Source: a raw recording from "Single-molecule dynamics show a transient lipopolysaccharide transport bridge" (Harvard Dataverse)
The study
The authors label one subunit at a time of the machine that carries LPS from the inner to the outer membrane (LptA, B, C, D or E) in bacteria, inferred to be live Escherichia coli, and follow single spots by TIRF microscopy, which lights only the side of each cell next to the coverslip.

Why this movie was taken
It is one of many recordings collected to track each subunit in untreated cells; other sets in the archive measure spot lifetimes or alter the machine. Yellow to white is labelled LptD, the outer-membrane barrel (tag and exact dye unknown). Blue is cell bodies, from one inverted phase-contrast still taken about 35 s earlier and repeated in every frame; it cannot show change and may be slightly offset. There is no stimulus. These are the first 150 of 500 frames, 0.10 s apart (0 to 15.2 s), cropped to a spot-rich 30.7 µm square, 0.080 µm per pixel, smoothed, static background subtracted, fixed contrast, no bleach or drift correction. The brightest objects saturate. Spots can vanish by bleaching, blinking or leaving the lit zone; some may be dye on the glass.

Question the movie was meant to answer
Where do LptD spots appear relative to the cells, how much does each move from frame to frame, and how long does it stay visible?

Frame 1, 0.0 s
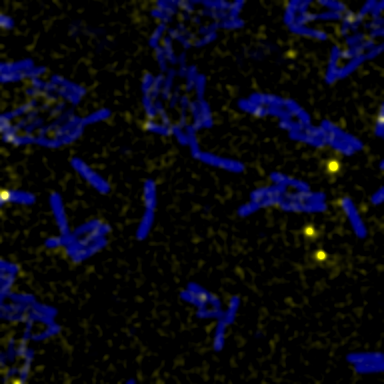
These rods, probably *E. coli*, must keep supplying lipopolysaccharide (LPS) to the outer leaflet of their outer membrane, where it forms a barrier against many antibiotics and detergents. From other work, the ATPase LptB drives LptFG, with LptC, to extract LPS from the inner membrane. LPS then crosses the periplasm along a bridge of LptA, whose far end docks on the periplasmic domain of LptD. The LptD barrel, plugged by LptE, inserts LPS into the outer leaflet. Outer-membrane proteins generally diffuse little because LPS and neighbouring barrels crowd them, so LptD is expected to stay nearly still whether or not a bridge is attached; its mobility alone may not report bridging.

Here the cells lie singly and in packed clusters, and labelled LptD is sparse: a bright spot sits near one end of a rod at the field's edge, another lies on a cell at the opposite edge, and fainter signals overlap the clusters. Those faint signals could be single LptD molecules, out-of-focus label or cell autofluorescence. The three brightest isolated spots lie on bare glass, so they are probably stuck dye or shed material rather than LptD working in an envelope. One frame cannot show motion or lifetime.

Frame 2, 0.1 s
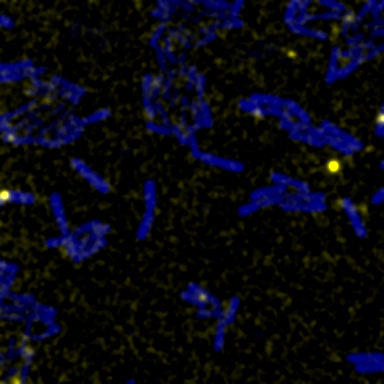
The cell-associated LptD signals hold their places over this first 0.1 s, as expected for a barrel held in a crowded outer membrane. The bright signals on the rods at the two opposite edges stay put, as do fainter ones on the small group of cells below centre and on the upper chain of cells. One step this short argues against freely diffusing protein, which would probably blur or travel about a micrometre, but a slowly diffusing membrane protein could look just as still.

The clear change is off the cells: two of the three bright spots on bare glass vanish within one frame, while the third persists. They may have bleached, blinked or drifted out of the lit layer. Loss of both together makes passing material at least as likely as the stuck dye I favoured earlier. Neither loss measures how long LptD stays in an envelope. Fainter signals in the packed clusters change no more than flicker.

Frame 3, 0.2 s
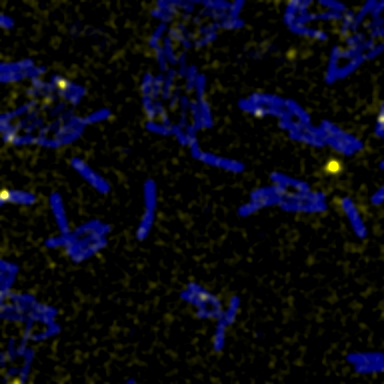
A labelled LptD signal switches on within one frame on a rod at the margin of a packed cluster, where nothing stood above background 0.1 s earlier. This is too fast to be a new barrel being made: in other work LptD folding and disulfide rearrangement, with LptE, take many minutes. No spot nearby at 0.1 s could obviously have moved there. More likely a dye already in the envelope left a dark state, or labelled material from the medium landed on or passed over the cell. The two losses off the cells keep that second option open, and whether the spot stays will help separate them.

The established LptD signals on the two edge rods hold position, again fitting slow diffusion in a crowded outer membrane. Fainter ones, on the upper chain and the small group below centre, stay within localisation and brightness noise, so they show no resolvable movement.

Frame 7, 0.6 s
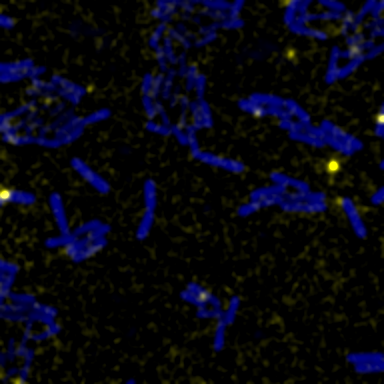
The signal that switched on at the cluster margin is gone by 0.3 s and has not returned there by 0.6 s, so it was visible in only one frame. That weakens the idea of LptD stably lodged there with its dye recovered from a dark state, although a brief blink remains possible. Labelled material passing through the lit layer now looks more likely. A faint spot just beyond the same cluster at 0.6 s is too isolated in time to link to it.

The LptD signals on the two edge rods and the small group below centre persist with no resolvable travel. The upper-chain signal dims around 0.4 s, then is seen again at nearly the same place, probably flicker of one retained label. Shifts of roughly 0.15 µm or less over 0.4 s suggest diffusion no faster than about 0.01 µm²/s, fitting a crowded outer membrane. The bright spot on glass is equally still, so stillness cannot distinguish a bridged barrel from an idle one or from stuck dye.

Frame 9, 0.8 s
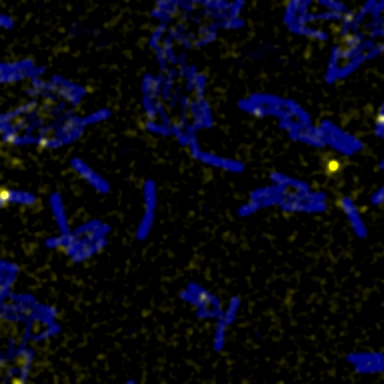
The upper-chain LptD appears to stay put while its dye flickers: its signal sinks nearly to background at 0.7 s and returns at 0.8 s in almost the same place. This second dim-and-return supports one retained label over successive arrivals, so a 0.1 s gap need not mean LptD has left the envelope or come apart. The signals on the two edge rods and the small group below centre also stay in place, still fitting slow diffusion in a crowded outer membrane.

A new signal switches on at 0.8 s along the lower margin of the packed cluster near the left-edge rod, while a fainter neighbour there persists across the interval. Dye recovery or arriving material could explain the new spot; one frame cannot decide.

Off the cells, a spot fades at 0.7 s and is gone by 0.8 s without obvious travel, probably glass-bound dye that blinked or bleached partway through an exposure.

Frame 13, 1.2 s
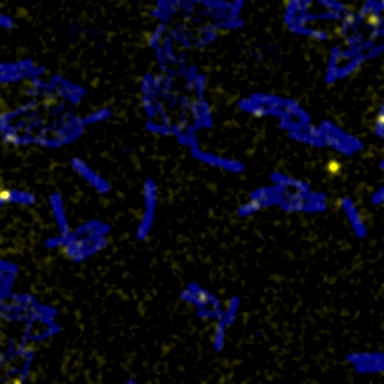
LptD in the established spots remains confined: the labels on the two edge rods, the upper chain and the small group below centre show no resolvable travel over another 0.4 s. About a second without net drift fits slow diffusion in a crowded outer membrane, but cannot tell LptD docked to an LptA bridge from an unbridged barrel.

The label that lit up on the packed cluster near the left-edge rod at 0.8 s is gone by 0.9 s, while its fainter neighbour persists. With no spot nearby to mark a path, a brief blink and labelled material passing through the lit layer both remain possible.

A different signal switches on at 1.1 s in the cluster at the upper-right corner and is still at the same place at 1.2 s. That briefly held position favours attached label, probably a dye leaving a dark state or material that has just landed, over freely passing protein. A faint signal on the cluster right of centre appears only at 1.2 s and may be flicker.

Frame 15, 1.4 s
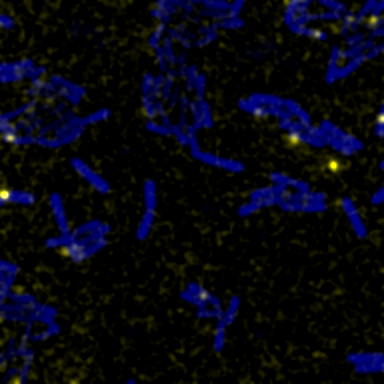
A new label lights up at 1.4 s on the lower margin of the upper chain, with nothing distinct there at 1.3 s. It cannot be the chain's established LptD having moved, because that fainter signal is still in place more than 3 µm away. A dye recovering in an envelope or labelled material arriving from the medium could each explain it, and its position at the cell edge, with a slightly offset cell image, leaves attachment to glass possible. A weaker signal also appears at 1.4 s on a rod in the upper-right cluster.

The label that came on at 1.1 s in that corner stays put through 1.4 s, strengthening the case for attached rather than passing material. The faint signal right of centre is gone by 1.3 s, consistent with flicker.

LptD on the edge rods and the small group below centre still shows no resolvable travel, as expected for slow outer-membrane diffusion.

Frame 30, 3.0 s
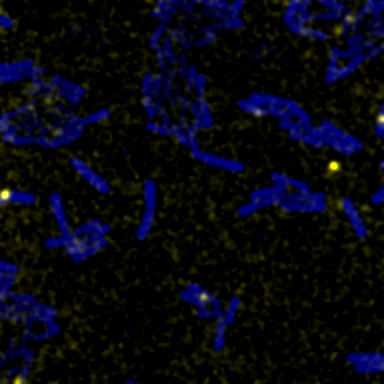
LptD remains confined while individual labels brighten and dim around it. The labels on the two edge rods, the upper chain and the group below centre shift no more than roughly 0.1-0.2 µm over 1.6 s. That tightens the rough diffusion estimate to about 0.005 µm²/s or less, fitting a barrel held in a crowded outer membrane, though still not revealing whether an LptA bridge is docked.

The label at the upper chain's lower margin is gone by 1.5 s, a one-frame event suggesting a brief blink or passing material. The corner label that appeared at 1.1 s is gone by 1.6 s, while a fainter neighbour about 2 µm away, present since the start, persists. On the large left-hand cluster, the lower-margin label, also present since the start, nearly doubles in brightness from 1.4 to 2.7 s, then falls back within one frame and dips further at 3.0 s, all without travelling. A second dye lighting up beside it for 1.3 s, or one dye changing its output, fits better than diffusion.

Beside the small cluster near the left-edge rod, a signal reappears intermittently at one site, probably retained, blinking label. The stationary glass spot dims and recovers too, so flicker needs no LptD activity.

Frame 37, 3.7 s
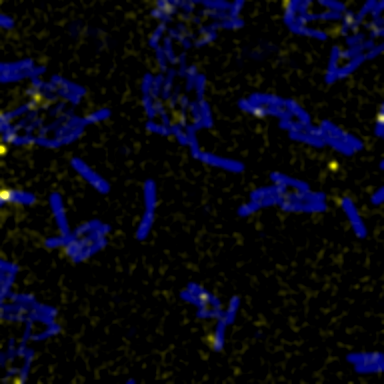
LptD in the established spots stays confined for another 0.7 s: labels on the two edge rods, the upper chain and the group below centre show no resolvable travel, so the slow-diffusion estimate stands.

New bright material appears at 3.7 s just beyond the large left-hand cluster, at the field edge and clear of the cell image. It is several times brighter than the chain label, so loose label or a particle landing on the glass is likelier than one barrel in an envelope. A weaker signal lights up in the same frame inside that cluster. The cluster's lower-margin label stays lit through the interval at its former site, so its low point at 3.0 s was flicker, not bleaching. Signals on the small cluster near the left-edge rod light up at places up to about 1 µm apart, weakening my single-site reading; separate molecules or background flicker may contribute.

A label appears by 3.5 s beside the lower rod of the group below centre and persists near its tip through 3.7 s, favouring attachment to the envelope or nearby glass. A flash on the cluster right of centre lasts only the 3.3 s frame.

The glass spot drops abruptly by 3.5 s, then partly recovers without moving, suggesting blinking, perhaps among several dyes.

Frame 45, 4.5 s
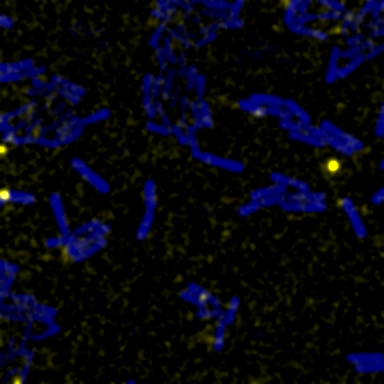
The LptD label on the right-edge rod goes dark in one step: it is bright at 4.0 s, absent at 4.1 s and still absent at 4.5 s. Having held one place for four seconds, that LptD more likely lost its dye's emission, by bleaching or a long dark state, than diffused away, though its closeness to the field edge leaves some doubt. The abrupt drop would fit a single dye, but the label was at least twice as bright as the upper-chain one, so a particle leaving is not excluded. Four seconds is therefore a minimum for how long LptD stayed, not its residence time.

Labels on the left-edge rod, upper chain and upper rod of the group below centre stay confined. The label beside that group's lower rod weakens to about two-thirds from 4.2 s but stays visible in place, as partial flicker or a change of depth would give. The signal inside the large left-hand cluster is gone by 4.0 s. A faint label near the tip of the lone right-hand rod stays lit at one site, suggesting attachment.

The glass spot instead brightens steadily from 4.0 to 4.5 s without lateral movement, which single-dye blinking explains poorly; a multi-dye particle, perhaps shifting toward the glass, fits better.

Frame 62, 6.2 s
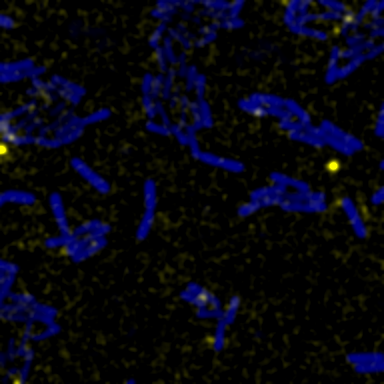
The LptD label on the left-edge rod goes dark after holding one place for more than five seconds: it weakens in the 5.5 s exposure, is absent at 5.6 s and is not back by 6.2 s. No displaced spot appears nearby, so bleaching or a long dark state is likelier than LptD suddenly diffusing away. Its closeness to the field edge leaves some doubt. It was about five times as bright as the upper-chain label, so several dyes, or a particle that left, remain possible.

LptD on the upper chain and on the upper rod of the group below centre stays within roughly 0.2 µm over six seconds, lowering the rough diffusion estimate to about 0.002 µm²/s or less, as expected for a crowded outer membrane. The chain label brightens by about a third from 4.6 s without moving, the opposite of bleaching.

The label beside that group's lower rod regains full brightness by 4.6 s at its former site, so its dimming was reversible. In the upper-right cluster, a label lit since the start also holds one place. Flashes on the small left cluster instead fall over 1 µm apart, favouring separate labels or background. The glass spot's brightening has reversed, weakening my idea of a particle settling.

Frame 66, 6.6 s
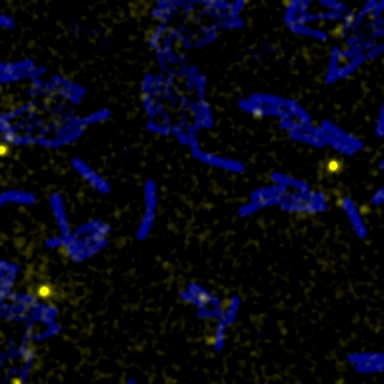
Labelled material, probably not LptD in an envelope, appears abruptly on bare glass beside the lower-left cluster at 6.6 s. Nothing stood there at 6.5 s, and the spot lies roughly 1 µm beyond the nearest cell image. It is more than six times as bright as the upper-chain label and has a faint halo, so a multi-dye aggregate or shed membrane fragment arriving from the medium is more likely than one barrel. A dye recovering on the glass remains possible, and only later frames can show whether it stays.

Established LptD labels on the upper chain and the upper rod of the group below centre remain confined, so the slow-diffusion reading stands. The label beside that group's lower rod weakens slightly at 6.4 s but stays visible in place, again favouring a retained, flickering dye. In the upper-right cluster, the long-lived label dims for the single frame at 6.4 s and is back to its usual brightness at 6.5 s, so a brief loss of signal need not mean LptD has left.

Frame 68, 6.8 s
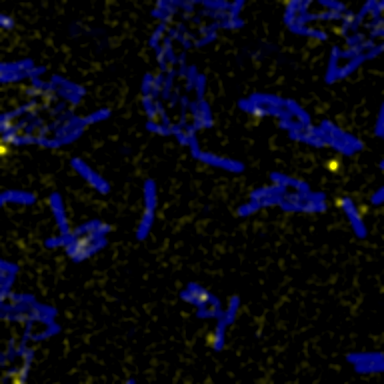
The bright material beside the lower-left cluster touches the glass only briefly: it dims at 6.7 s without moving and is gone by 6.8 s. Its fixed position for two frames fits transient sticking followed by release, or rapid bleaching or blinking, and says nothing about LptD residence in an envelope.

At 6.8 s a broad, diffuse signal about 1 µm across appears on the small cluster near the left-edge rod. A confined barrel should give a compact spot, so out-of-focus label or material moving during the exposure is likelier. The vanished glass material probably did not cross to it, since nearly 5 µm in 0.1 s is implausible for a large particle. A fainter, more compact signal also appears on the rod in the upper-left corner, but one frame cannot separate attachment from flicker.

Labels on the upper chain and the group below centre hold position, as do the two faint ones flanking the lone right-hand rod, so slow or absent diffusion still fits.

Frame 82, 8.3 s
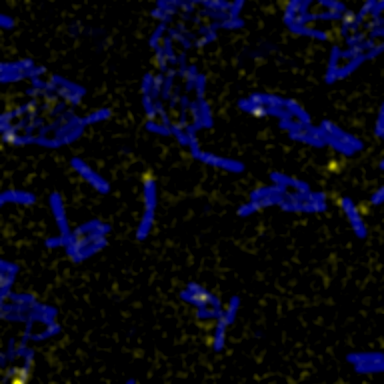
A label now lights at one end of the lone rod between the clusters: it switches on at 7.2-7.3 s, weakens at 7.8 s without going fully dark and is stronger again by 8.1-8.3 s. Staying lit at one site for a second favours an attached, flickering label over passing material. It could be LptD held near the pole, but it sits just beyond the cell image, so dye on the glass remains possible.

LptD on the upper chain and the upper rod of the group below centre flickers without resolvable travel, extending its confinement past eight seconds.

In the upper-right cluster, labels over 1 µm apart brighten at different times, but both are visible at 7.8 s, so separate labels fit better than one LptD jumping.

The broad signal on the small left cluster is gone by 7.0 s; weaker signals along that margin follow but leave no clear path, consistent with passing or out-of-focus label. The bright material below the large left-hand cluster, in place since 3.7 s, is lost within about one frame near 7.6 s without visible travel, probably by bleaching or release from the glass, though it may have left the field.

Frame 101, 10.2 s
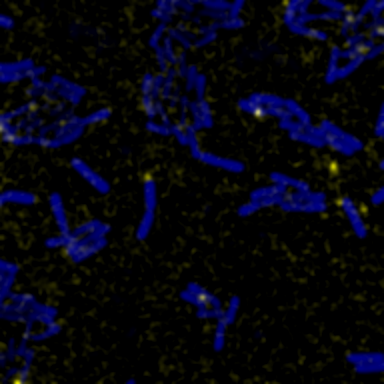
LptD in the two long-lived spots, on the upper chain and on the upper rod of the group below centre, stays confined past ten seconds. Each scatters by only about 0.04 µm along either axis, with no growth from one frame to many seconds, lowering the rough diffusion limit to about 0.0001 µm²/s, still without revealing whether an LptA bridge is docked.

A bright label appears at 9.2 s at the opposite pole of the lone rod between the clusters and is absent at 8.9 and 9.6 s. The label at the first pole is still lit then, so one LptD did not cross the cell; a brief dye recovery or passing material is likelier.

The label beside the lower rod of the group below centre goes dark in one step at 9.2 s and stays dark, after almost six seconds lit at one site. Bleaching of one dye fits best, though a long dark state cannot be excluded. In the upper-right cluster, a label in the gap between cells, faintly lit since the start, drops sharply at 10.2 s, while three other separated labels are visible, supporting several independent molecules. The glass spot keeps flickering in place.

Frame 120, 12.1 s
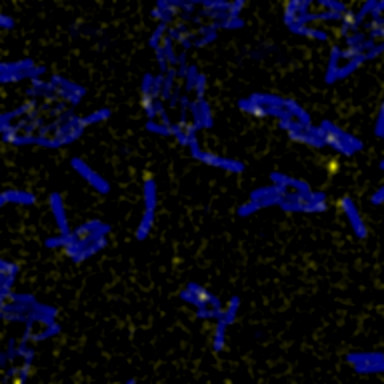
A second LptD label lights up on the upper chain by 11.2 s, about 6 µm from the long-lived one, and holds its site through 12.1 s with no resolvable travel. Both are lit together, so the first LptD did not move there. Nearly a second at one place favours attached label, probably a dye leaving a dark state in an envelope, over material passing through the lit layer.

The long-lived LptD signals on that chain and on the upper rod of the group below centre stay confined past twelve seconds, so the slow-diffusion limit stands.

In the upper-right cluster, two of the three labels seen at 10.2 s fade while the third persists, again fitting independent dyes. Beside the lone right-hand rod, one flanking label doubles for a single frame at 10.4 s, weakens, then goes dark at 12.0 s without travelling, as a bleaching or blinking dye would; the other stays lit in place.

On the lower-left cluster, flashes at 10.5 and 10.8 s lie nearly 3 µm apart, too far for outer-membrane diffusion this slow; separate labels or loose material are likelier. Another bright flash fills one frame at 11.7 s in the large left-hand cluster. The glass spot dims, then brightens again by 11.5 s without moving.

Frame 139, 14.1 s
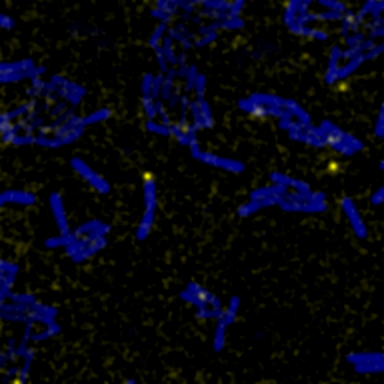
The label at one pole of the lone rod between the clusters nearly doubles in brightness at 13.3 s within one frame, without moving; it sinks back briefly at 13.9-14.0 s and is bright again at 14.1 s. The spot narrows only slightly as it brightens, so a second dye blinking on at the site is as plausible as a particle or the cell's free tip moving deeper into the lit layer. The signal still lies just beyond the cell image, so LptD in the polar envelope is not established.

The brightest event is a one-frame flash at 12.5 s on bare glass below the left-edge rod, as bright as the flash at 6.6 s; it is probably loose material touching down, not LptD in an envelope. A steadier label switches on at 13.5 s on glass just beyond the upper-right cluster and holds its site.

The second LptD label on the upper chain keeps its site through 14.1 s, about three seconds in all, strengthening the case for attached label. The two long-lived spots remain confined past fourteen seconds, so the slow-diffusion limit holds.

The label at the small left cluster's margin, clearest at 12.8-13.1 s, is gone by 13.5 s, and the remaining one flanking the lone right-hand rod sinks close to background at 14.1 s. Neither leaves a path, so bleaching or blinking is likelier than travel along the envelope.

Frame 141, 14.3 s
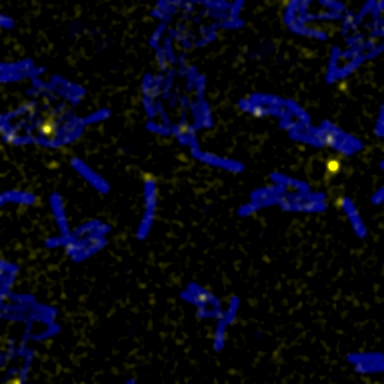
A bright label builds up inside the large left-hand cluster over two frames: only a faint signal lies there at 14.1 s, a compact spot with a broad halo at 14.2 s, and a brighter one at the same place at 14.3 s. The rise, the halo and a brightness well above the confined LptD spots suggest material settling onto the cells or the glass between them, perhaps carrying several dyes. LptD whose dye switched on partway through an exposure remains possible.

The label at the pole of the lone rod fades over the same 0.2 s without travelling, so if something did settle there, it did not stay; blinking, or a tip moving in and out of the lit layer, also fits. A label returns beside the lone right-hand rod, making the loss noted at 14.1 s probably a dark interval. The glass spot brightens in place.

LptD on the group below centre and both labels on the upper chain stay confined. The chain label nearer the glass spot keeps within about 0.15 µm from frame to frame, no more than localisation noise.

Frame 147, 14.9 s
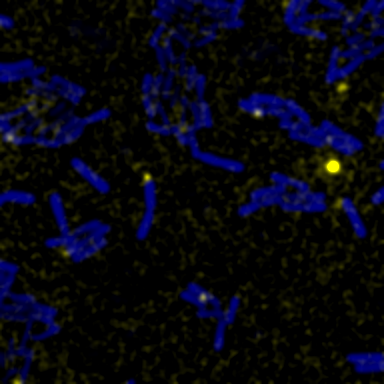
The bright material inside the large left-hand cluster proves short-lived: it dims in place at 14.4 s and is gone by 14.5 s, about 0.3 s after its clear appearance, with no displaced spot nearby. My suggestion that it was settling there needs weakening, because it did not stay in view; brief contact followed by release, or fast blinking or bleaching, fits better. It says little about LptD residence in an envelope.

LptD on the group below centre and both labels on the upper chain keep their sites while flickering. The chain label nearer the glass spot dims by 14.9 s without drifting.

The label at the pole of the lone rod regains brightness without travelling, again favouring retained, blinking dye or a tip moving within the lit layer. The glass spot also brightens sharply at 14.9 s, so such fluctuations need no LPS transport.

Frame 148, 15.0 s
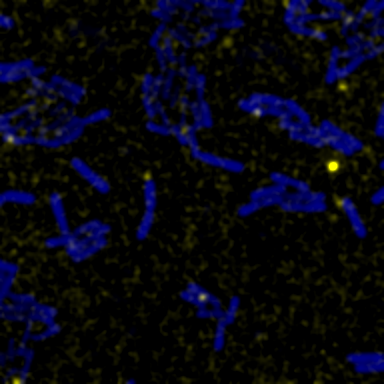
LptD remains confined over this 0.1 s step, and only brightness changes. The upper-chain label nearer the glass spot sinks to a weak, smeared signal barely above background, with no compact spot nearby to suggest that LptD moved away. One frame cannot separate another dark interval from bleaching, but this chain's labels have flickered before, so loss from the envelope is not the favoured reading. The chain's other label and the one on the upper rod of the group below centre keep their sites, the latter slightly brighter.

The label at the pole of the lone rod dims in place, and the glass spot falls back from its 14.9 s surge without moving. With signals on cells and on glass both fluctuating independently, brightness here probably reports dye behaviour or depth in the lit layer. It cannot show whether LptD is docked to an LptA bridge or inserting LPS.

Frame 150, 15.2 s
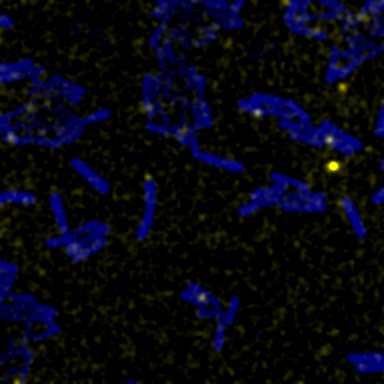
LptD on the upper chain has gone through a brief dark interval without leaving the envelope: the label nearer the glass spot, almost lost at 15.0 s, is compact again by 15.1 s and brighter at 15.2 s, with no resolvable displacement from its faint remnant. This weakens bleaching as the cause of the dimming, since a bleached dye would not recover, and favours blinking, though a second label at the same site or a change of depth in the lit layer remains possible.

The chain's other label and the one on the upper rod of the group below centre hold their sites, the latter dimming slightly. The labels at the lone rod's pole and beside the lone right-hand rod fade in place; earlier recoveries make dark intervals plausible.

Over 15 s, the long-lived LptD spots stay confined, fitting a barrel in a crowded outer membrane. Because labels go dark and recover, visible duration understates residence, and stillness alone cannot reveal a docked LptA bridge.

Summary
In *E. coli*, LptB2FG, with LptC, pulls LPS from the inner membrane and pushes it along an LptA bridge to LptD-LptE, which inserts it into the outer leaflet. That pathway is known from other work; this movie shows only where labelled LptD sits. Four labels overlapping cells, on the upper chain, the upper rod of the group below centre, the lower margin of the large left-hand cluster and the upper-right cluster, kept their sites from 0 to 15.2 s while flickering. A second upper-chain label appeared by 11.2 s, nearly vanished at 15.0 s and recovered by 15.2 s. Other labels went dark without visible travel: right-edge rod at 4.1 s, left-edge rod at 5.6 s, and beside the group's lower rod at 9.2 s, after almost six seconds lit. Brief bright signals, beside the lower-left cluster (6.6-6.7 s), below the left-edge rod (12.5 s) and inside the large left-hand cluster (14.2-14.4 s), probably came from loose material. Confinement fits a barrel held in a crowded outer membrane. No LPS transport or bridge assembly was visible.

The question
Partly. Position: LptD labels overlap single rods and clusters (0.0, 6.2, 15.2 s), but others lie on glass, and the offset cell still prevents exact placement in the envelope. Movement: the two clearest labels, on the upper chain and the group below centre, scattered by about 0.04 µm per axis at any interval up to several seconds and their mean positions shifted by less than 0.05 µm in 12 s, so diffusion is about 0.0001 µm²/s or less, answered fairly well for these few. Rapid rattling in a tiny domain, as reported for another outer-membrane barrel (PMC5147803), would average out in a 0.1 s exposure. An equally still spot on glass shows that immobility alone does not prove membrane attachment. Duration: from one frame to over 15 s, with the longest cut off by the clip. Blinking, bleaching and field edges make these visible times, not LptD residence times, and bridge docking stays unresolved.

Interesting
1. The label at the large left-hand cluster's margin nearly doubled from 1.4 to 2.7 s, then fell back in one frame, without moving. A second labelled LptD within about 0.1 µm could have lit up, fitting the LptD islands seen by antibody labelling (PMC11912417). Confidence is low: one dye can change brightness. Count bleaching steps per spot, or label LptD in two colours.

2. A label stays lit, with flicker, at the lone rod's pole (7.3-15.2 s), and another near a tip of the lone right-hand rod throughout. In other work, old outer-membrane porin is displaced toward poles (PMC11912417), so this could be retained, older LptD. Confidence is low: few cells, and both lie just outside the cell image. Pulse-chase labelling with a simultaneous membrane stain would test it.

3. Bright, short-lived signals at 6.6, 12.5 and 14.3 s, the first two about six times brighter than the confined labels, could be shed membrane vesicles carrying several LptD molecules. Confidence is low; dye aggregates fit equally well. Image a lipid dye alongside LptD, with washed cells, cell-free supernatant and dye-only controls.

